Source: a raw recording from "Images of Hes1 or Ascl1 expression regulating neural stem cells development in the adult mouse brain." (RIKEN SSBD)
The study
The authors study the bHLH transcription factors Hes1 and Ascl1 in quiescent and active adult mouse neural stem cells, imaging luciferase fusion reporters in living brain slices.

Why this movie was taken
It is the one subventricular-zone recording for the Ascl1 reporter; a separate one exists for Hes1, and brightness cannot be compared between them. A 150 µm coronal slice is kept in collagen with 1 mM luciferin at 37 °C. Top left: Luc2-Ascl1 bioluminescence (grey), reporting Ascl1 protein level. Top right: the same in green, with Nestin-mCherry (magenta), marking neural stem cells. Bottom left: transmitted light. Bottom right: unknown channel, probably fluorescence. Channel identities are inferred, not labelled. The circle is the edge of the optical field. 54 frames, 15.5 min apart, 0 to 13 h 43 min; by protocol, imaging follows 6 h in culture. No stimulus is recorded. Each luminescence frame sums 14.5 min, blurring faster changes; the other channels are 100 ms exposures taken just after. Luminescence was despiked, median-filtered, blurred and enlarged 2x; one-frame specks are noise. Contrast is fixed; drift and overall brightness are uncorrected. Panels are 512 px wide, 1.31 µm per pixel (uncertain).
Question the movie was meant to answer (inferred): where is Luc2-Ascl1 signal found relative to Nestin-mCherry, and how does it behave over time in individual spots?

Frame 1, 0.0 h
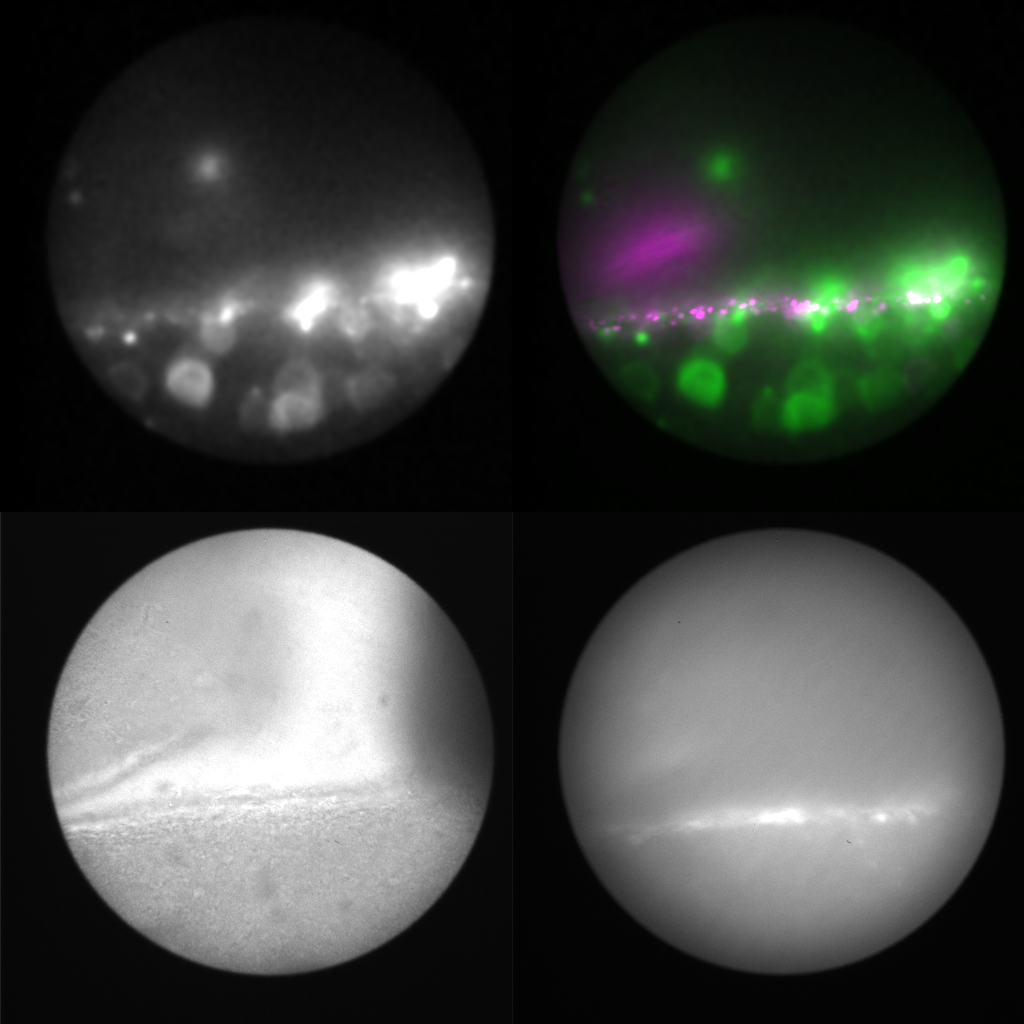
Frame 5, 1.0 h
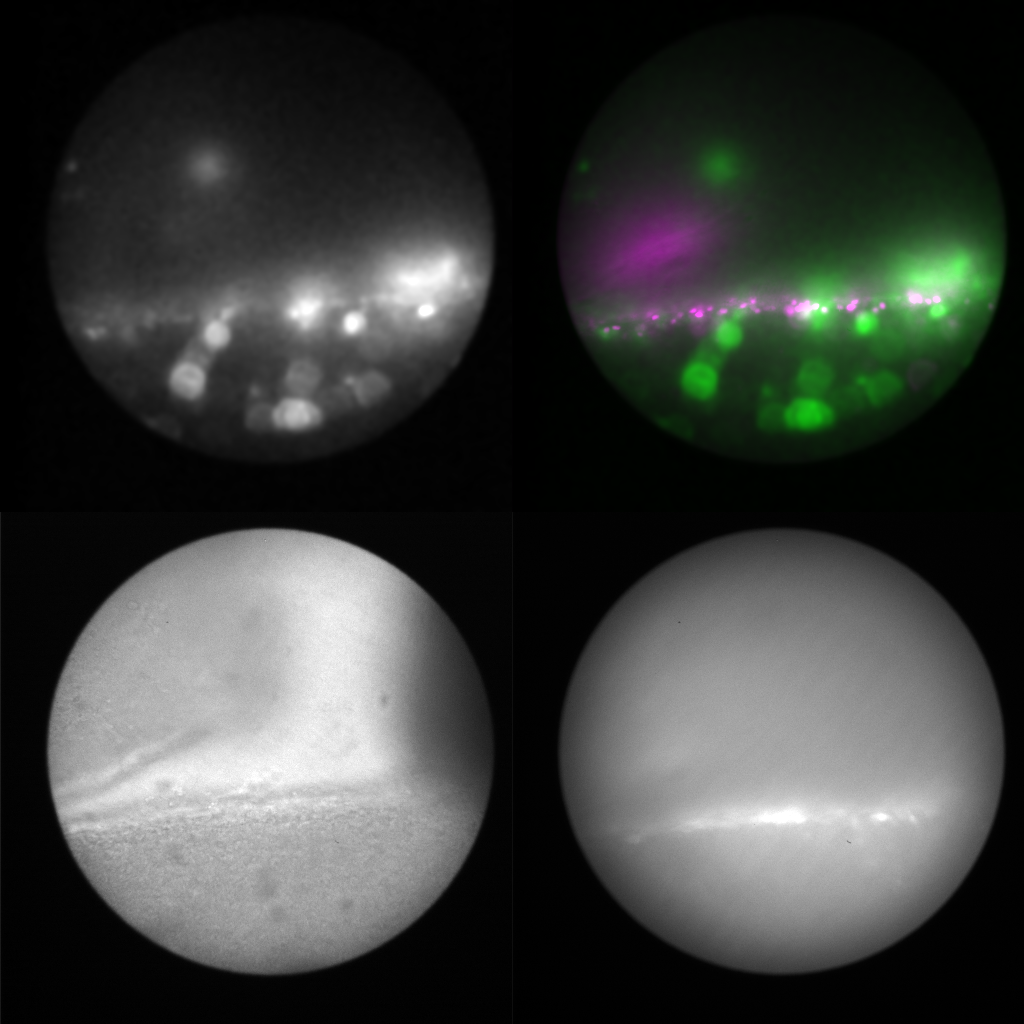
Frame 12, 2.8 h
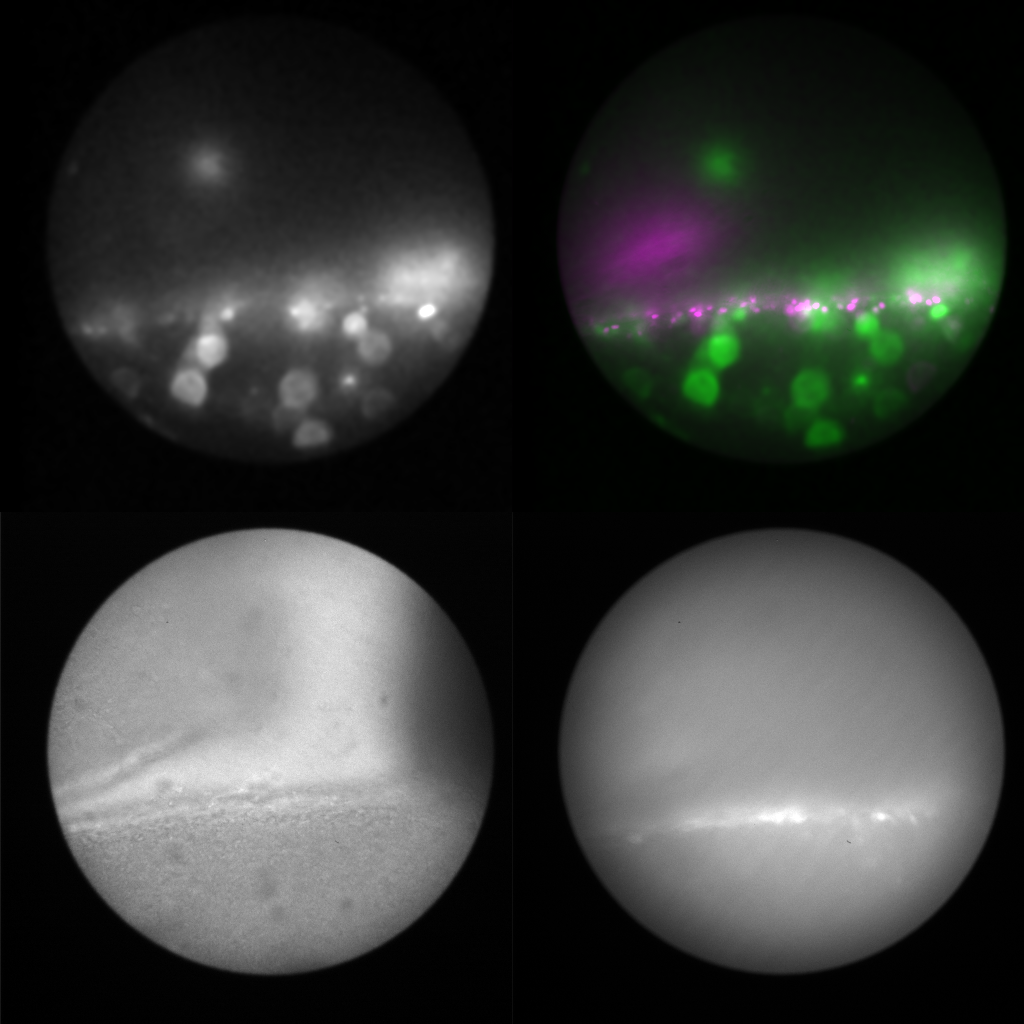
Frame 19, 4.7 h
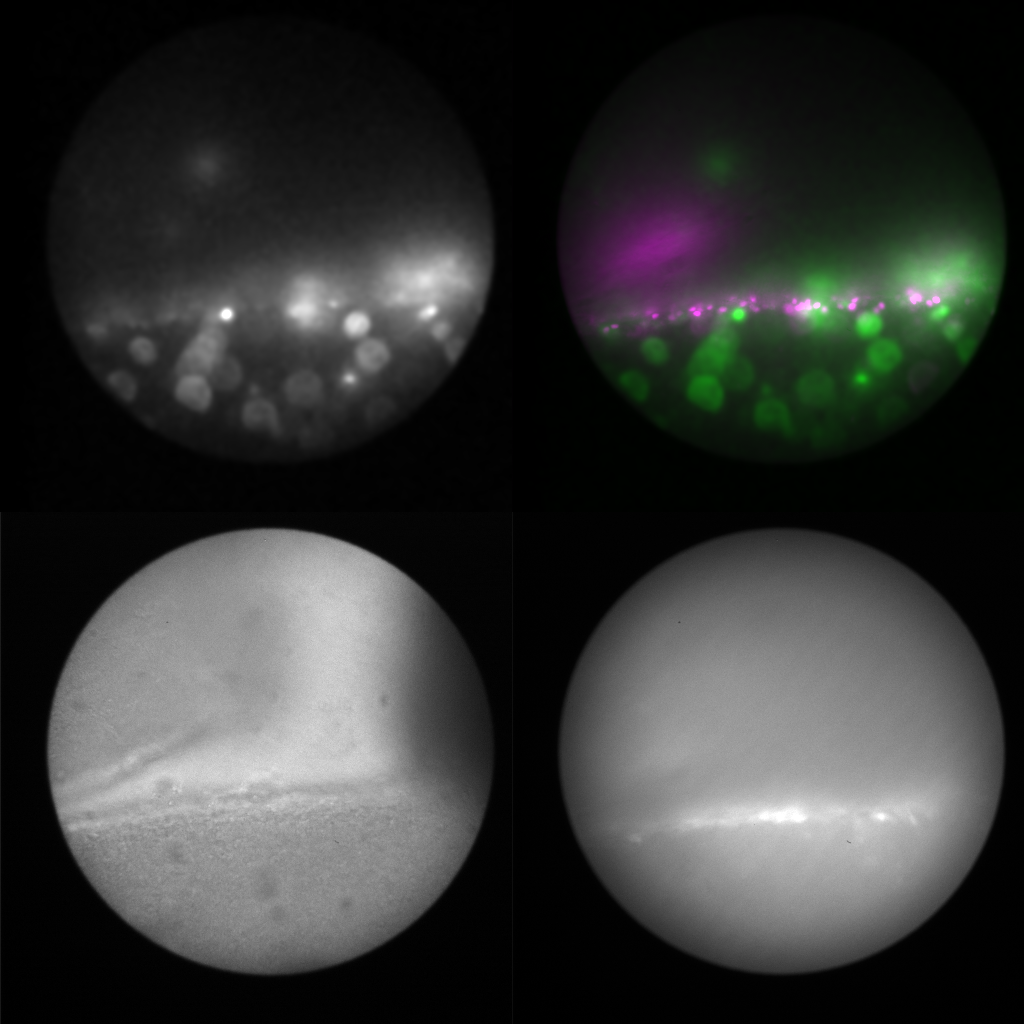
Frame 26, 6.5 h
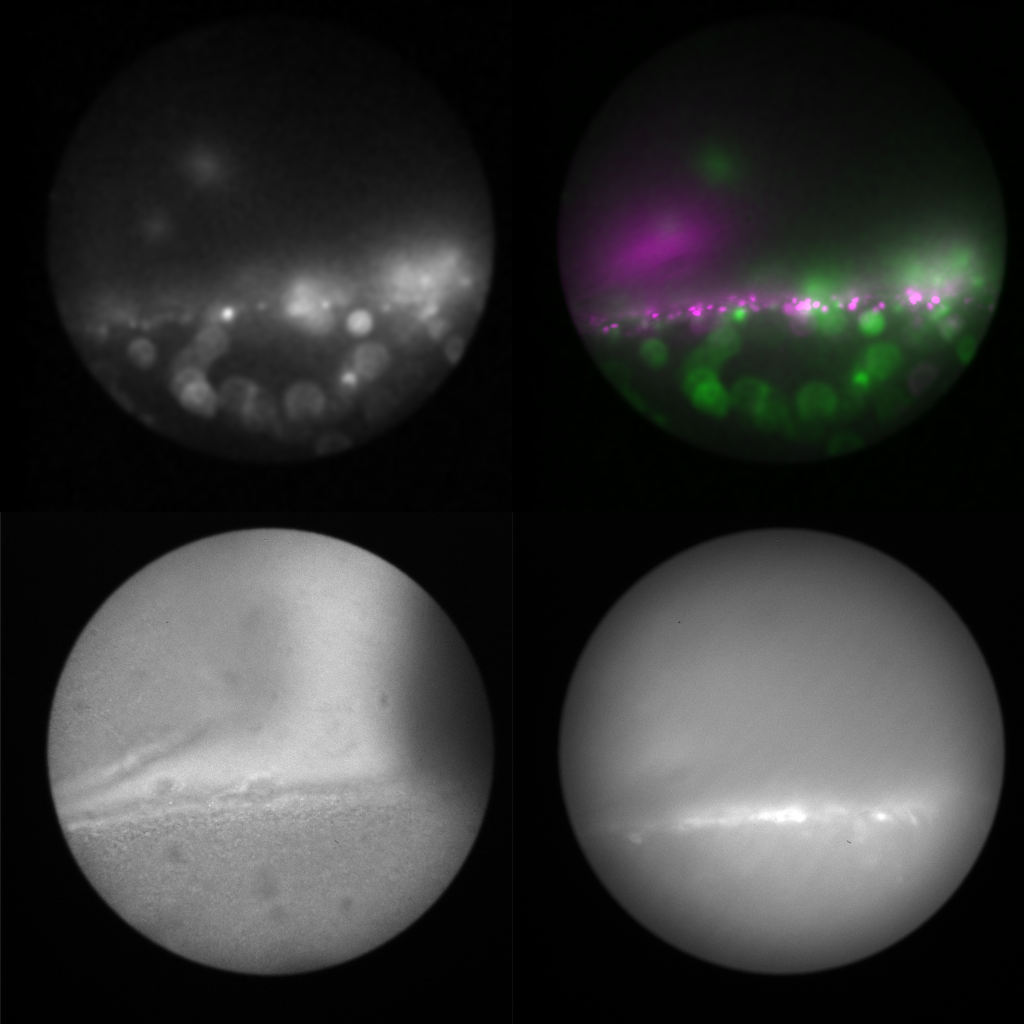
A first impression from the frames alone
One wall site may feed successive Ascl1-positive cells along a single track. A source beneath this wall site shifts away during the first 2.6 h. Another overlaps the same track near 3.9-4.1 h, and by 4.7 h a continuous string of discs joins the wall source to the far-end group. Linking discs remain to about 9-10 h. The notes treat these as separate moving sources, but repeated use of one path suggests an inferred local exit route: progeny of one clone, chain migration, or cells guided by a vessel or process. The compact wall source persists at its origin. Lineage is not shown.

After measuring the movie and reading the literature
Glowing-cell string not traced to one site
In one mouse brain slice, blurred glowing sources that are probably cells shift away from the ventricle wall and overlap into what looks like a string, but none of the four followed was seen to leave the bright wall spot at its top, and one appears to leave the route.

The string of light is real, but feeding from one wall site is not supported: none of four followed discs was seen to leave the bright wall spot. The tests that would decide origin, depth and identity (clonal labels, z-stacks, staining) cannot be run here.

Adult SVZ stem cells line the ventricle wall. In slices, their Ascl1-positive, Dcx-negative progeny were reported stationary while neuroblasts moved (PMC2780296). A site releasing successive Ascl1-positive cells would therefore matter.

Some sources do move. If fixed discs merely faded in and out, middle frames should be mixtures of the first and last. Static controls fit that closely (worst residual 0.20-0.23). Disc M3 does not (0.72), M1 departs modestly (0.31), and M4 (0.27) cannot be separated from a cross-fade. Each shifts 15-25 px, about 7-12 um/h at the uncertain scale, while tissue drift stays under half a pixel.

The discs look out of focus: early ones shrink together, and some isolated ones are clipped toward the field edge, although that test and the radius trend were mixed. At about 35 px wide, they exceed the distance each corridor disc moves. Projection, with 14.5-min exposures, could thus make a few separate sources look continuous, and one part of the string is static.

The proposed source is the weak point. The wall spot holds position within about 1 px from frames 12 to 50. The first mover is already separate in frame 1, and the fitted link from the spot starts at background level. At frames 33-34 a compact source beside the spot steps toward the head of the string and spreads. The light then lost is about 11 px left of the spot, whose core is unchanged. This may be a neighbouring cell entering the corridor, or fading; my earlier estimate of constant light depended on the baseline and is withdrawn. Disc D1 appears to leave the corridor after frame 16, with a weak early fit.

Outward motion is not special to this site: ten linked fragments shift outward, none inward, fourteen little, and five of the ten lie elsewhere. Fragments are not independent cells. No vessel or process shows in transmitted light or mCherry, though a deep one would be missed.

Best reading (70%): several Ascl1-reporter sources shift outward off focus and overlap in projection. Whether they are progenitors or early neuroblasts, move within tissue or on its surface, or share a clone is untested.

What remains new is modest: moving sources marked by an Ascl1 fusion that should turn over fast (PMC4523821). The record reports none of this, and the paper could not be opened. One slice, no replicate.

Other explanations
1. One wall site feeding successive progeny: about 7%. For: sequential discs in one corridor; f33-34 source near its head. Against: 0 of 4 discs seen leaving the spot; light lost 11 px to its left; D1 diverges. Lineage cannot be tested here.
2. Chain migration or a guide (vessel, process): about 12%. For: M1, M3 and possibly M4 share a corridor. Against: no linear structure there in transmitted light or mCherry, though a blurred or deep one would be missed; outward motion elsewhere.
3. Fixed discs switching on and off throughout: about 9%. For: M4 (0.27) is close to static controls (up to 0.23); static disc at (344,210). Against: M3 0.72, left mover 0.82.
4. Drift or refocusing alone: under 2%; channels shift under 0.5 px, static discs coexist.
Add-on, not exclusive: M1 divides around f15-18, giving D1 and M3, about 15%. Regional light falls smoothly and does not discriminate.

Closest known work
Nearest: PMC2780296 (opened, passages): two-photon imaging of adult SVZ slices. Mash1(Ascl1)+/Dcx-negative progenitors stationary (35 cells), neuroblasts motile; in one Mash1-GFP slice individual cells moved in stable chains, but that reporter persists in neuroblasts. Same: adult SVZ slices, Ascl1-related reporter, motile cells. Differs: short recordings, persistent GFP, no shared exit from one wall site. Left as new: moving sources marked by an Ascl1 fusion protein, with identity unproven.
PMC3558494 (opened, passages): neuroblasts migrating along vessels in post-stroke striatum, with long stationary periods; the contralateral striatum lacked Dcx cells. Injury model.
PMC4523821 (opened, passages): reporter-bHLH fusions, short half-lives (about 20 min for most bHLH factors), 2-3 h Ascl1 oscillation in cultured cells. No tissue migration in passages read.
PMC2669296 (opened, no matching passages; abstract): neuroblast migration in rat SVZ slice cultures after ischaemia.
PMC3069117 (abstract only): Ascl1 low in B cells, rising in intermediate progenitors.

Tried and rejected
First kymograph line lay beside the string, redrawn. Greedy linking fragmented movers. Local tracking jumped between overlapping discs. Endpoint-forced paths with shifted and reversed nulls did not by themselves prove M3, so a cross-fade test against static controls was added; it supports M3 and D1, M1 modestly, and leaves M4 open. The claim that the f33-37 source keeps constant light and drifts right was dropped after repeating it with three baselines. Vignette and radius tests were mixed. Regional light could not identify a division. mCherry inside and around the end disc is about equal, so gives no identity. Wall-spot brightness was not interpreted because it saturates.

